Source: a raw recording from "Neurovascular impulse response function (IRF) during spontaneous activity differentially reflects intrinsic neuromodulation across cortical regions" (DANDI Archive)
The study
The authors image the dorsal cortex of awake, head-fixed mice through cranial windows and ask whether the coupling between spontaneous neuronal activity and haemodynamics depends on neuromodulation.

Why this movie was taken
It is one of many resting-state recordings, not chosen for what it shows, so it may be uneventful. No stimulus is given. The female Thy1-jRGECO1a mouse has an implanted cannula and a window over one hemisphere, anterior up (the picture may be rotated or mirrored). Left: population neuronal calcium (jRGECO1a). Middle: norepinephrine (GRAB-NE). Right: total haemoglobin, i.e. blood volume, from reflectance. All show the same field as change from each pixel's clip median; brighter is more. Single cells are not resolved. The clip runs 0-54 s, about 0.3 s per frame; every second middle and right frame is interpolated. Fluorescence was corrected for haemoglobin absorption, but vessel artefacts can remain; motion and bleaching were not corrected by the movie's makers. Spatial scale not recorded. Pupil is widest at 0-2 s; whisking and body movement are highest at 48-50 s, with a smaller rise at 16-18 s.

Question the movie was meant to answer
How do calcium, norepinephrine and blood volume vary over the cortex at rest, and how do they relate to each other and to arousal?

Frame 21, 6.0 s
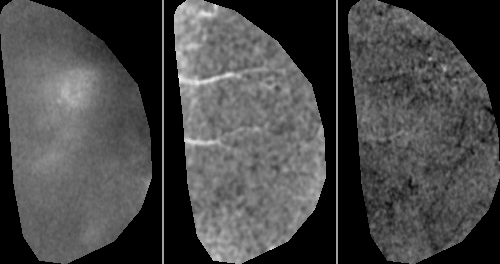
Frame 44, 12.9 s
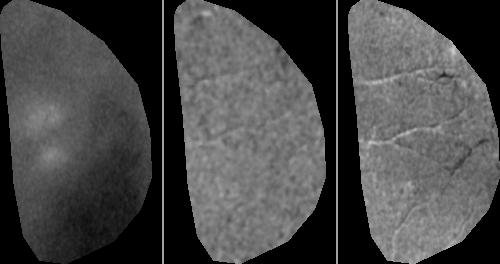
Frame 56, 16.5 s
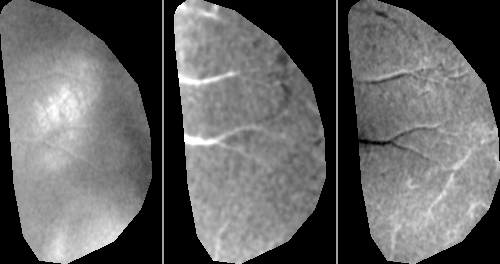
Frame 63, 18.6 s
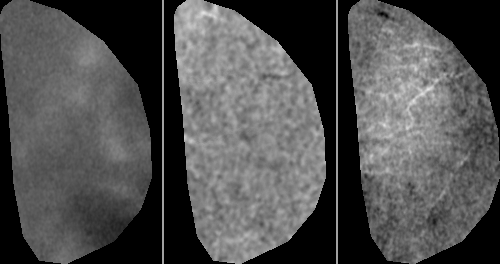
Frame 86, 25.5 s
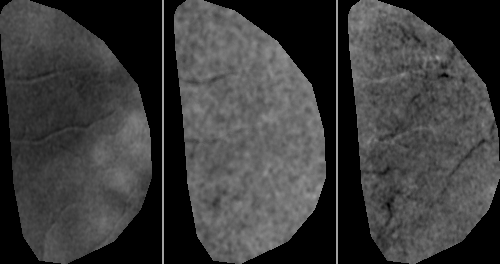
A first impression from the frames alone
A lone hook-shaped element, probably a small vessel segment, fills and empties on its own schedule and sometimes before its territory. The notes never mention it. The same small hook or V keeps one position and shape. It is depleted at about 3.0-9.0 s, full at 10.8-16.5 s, depleted again near 24.6 s, full at 33.9 s, depleted at 36.9 s and full at 41.4 s. At 10.8 s it is full while surrounding tissue is low and just before the broad 11.4 s firing. At 15.3 s it is full while the oblique artery is still indistinct, about 0.6-1.2 s before that artery fills. It often changes with one sign rather than as paired edges, and it holds a state for seconds, so simple displacement fits poorly. It could be a surface arteriole bend or penetrating arteriole with its own vasomotion, an early-responding site of the posterior supply, or a venule. A fixed mark on the window whose reflectance changes with focus is the main non-vascular alternative.

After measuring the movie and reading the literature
One small brain vessel partly breaks step
In two of three recordings labelled as the same mouse, one hook-shaped spot, probably a small surface vessel, carries more blood-volume change of its own than any other small posterior vessel measured, though most of its signal follows the surrounding tissue.

Two tests that the claim needs cannot be run: raw reflectance or a baseline image, to exclude a window mark, and angiography, to name the vessel. Two claims came out against the reader: the hook does not resolvably precede its territory, and it is not the only poorly coupled site.

What is seen is solid. A small hook in posterior-medial cortex brightens and darkens in blood volume while keeping place and shape. Its local contrast exceeds all 2578 random placements of the same mask, and changes with one sign over the whole hook. The same hook is found in 3 of 3 recordings labelled as this mouse, including one with the field shifted by about 10 px. A small pial vessel is the best reading; arteriole is inferred.

Most of its signal is shared with tissue (r 0.83). The unshared part is 14% of variance in the main clip and 12% in a second resting clip. None of 11 and none of 14 other posterior one-sign sites reach that, nor any of 300 random masks in each. In the pre-drug clip it is 5%, and 8 of 11 sites exceed it. So the claim holds in 2 of 3 recordings, for posterior cortex of one mouse. Over the whole window it is ordinary: 11 of 41 and 8 of 44 sites reach the hook's value, many anterior. The posterior limit was set after seeing this. Weak artery coupling is no mark of the hook, since 3 of 11 and 2 of 14 posterior sites match it. My first comparison vessels were picked from a list showing their artery coupling, so I dropped that contrast.

Could processing make it? Half the HbT frames are interpolated, so only real samples were used. Clipping touches about 1% of hook pixels. The per-pixel median removes the baseline, not the time course. The 54 s excerpt is too short to establish a rhythm or a stable rank. Ring subtraction at a territorial border can create part of the desynchrony, although half-rings keep coupling low (0.00-0.23 and -0.03-0.23). Motion proxies fail in both resting clips after detrending (p 0.75, 0.90), but reach p 0.014 in the pre-drug clip, and explained half of the undetrended main trace.

Timing leads are about -0.1 to +0.2 s, below the 0.6 s sampling. The local lead of 0.6 s in the main clip (p 0.014) repeats in 0 of 2. The dip after medial firing does not repeat in the second resting clip. GRAB at the hook probably reflects haemoglobin correction.

Spontaneous tone changes in single pial arterioles are known (PMC12096159). New here is only this persistent example. Cause is untested. The source paper was not found.

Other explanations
1. Window debris or mark changing with focus (about 0.1). Deciding test, raw single-wavelength reflectance or baseline image, cannot be run: neither is supplied. For: fixed over recordings; trunk components explain some contrast in rec_16137828 and, undetrended, in the main clip. Against: hook follows tissue volume (R2 0.69-0.91), and trunk components fail in the detrended resting clips.
2. Sideways displacement (about 0.03). Against: one-sign change; first trunk edge components give |r| <= 0.09 and R2 0.01-0.02 in resting clips.
3. Venule (about 0.2). Deciding test, angiography or oxygenation, cannot be run. Against: no raw lag behind artery or tissue in the main clip.
4. Early-responding supply site (about 0.07). For: main local contrast leads by 0.6 s, r 0.29-0.40, circular-shift p 0.014. Against: p 0.4-0.6 in rec_16137819, no lead in rec_16137828; no preceding calcium rise above the null in the resting clips.
5. Constriction after medial firing (about 0.08; overlaps the main explanation). For: main clip, r about -0.4 at 0.6-1.8 s, p below 0.014. Against: r about -0.12, p 0.14 in rec_16137819; ring subtraction can make the sign.
6. Local norepinephrine (about 0.03). GRAB at the hook tracks contrast (r 0.80, 0.89), as haemoglobin correction would produce; global GRAB |r| <= 0.23.

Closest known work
Nearest, opened: PMC12096159 (passages), two-photon tracking of ~0.1 Hz spontaneous vasomotion in individual pial arterioles of unanesthetized mice. Same: slow spontaneous change of single pial vessels. Left as new: one identified vessel found again across recordings, with a larger unshared component than posterior neighbours in 2 of 3; its diameter and identity are not measured here.
PMC13138759 (opened, passages): model; delayed myogenic feedback oscillates without neural input, and uncoupled segments act independently. Simulation only.
PMC7481125 (opened, passages): stimulus-evoked retrograde dilation in awake mice; a possible reason for a lead, which is not resolved here.
PMC12017770 (opened, passages): neurogenic arteriolar constriction, citing Devor et al. 2007 (not opened). Evoked, not one persistent vessel.
PMC11177117 (opened, passages): widefield system and haemoglobin correction; explains a vessel signal in GRAB.
PMC11526934 (opened, one passage): collaterals after stroke; nothing on spontaneous desynchrony there.
PMC4188025 (abstract only): oscillatory or irregular contractions in 71% of ear arterioles of conscious mice.

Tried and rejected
My first comparison, seven of eight small arterioles at r 0.73-0.80 with the artery against 0.13, is withdrawn as evidence: those sites were chosen after seeing a list that included their artery correlations. The replacement used all one-sign peaks without that choice, then posterior ones only; the posterior restriction was made after seeing the whole-field result. Whole field, rank is ordinary: unexplained variance reached by 11 of 41 (main), 8 of 44 (rec_16137819), 26 of 32 (rec_16137828). Artery coupling as low or lower: 17 of 41, 16 of 44, 19 of 32.
Robustness: hook-artery coupling over four ring sizes 0.13-0.18 (main) and 0.01-0.19 (rec_16137819); without the first 10 s 0.09 and 0.12; after trunk components removed 0.21 and 0.28.
A strict 'lone' census did not select the hook; one site was found in each of the main and rec_16137819 clips, two in another mouse. Body movement r 0.03, -0.12, 0.39; pupil r -0.48, -0.02, 0.19. In rec_16137828 a remote calcium correlation of 0.37 at lag 0 exceeded its null 0.33; not pursued. The blue patch beside the hook in a check is made by ring subtraction.

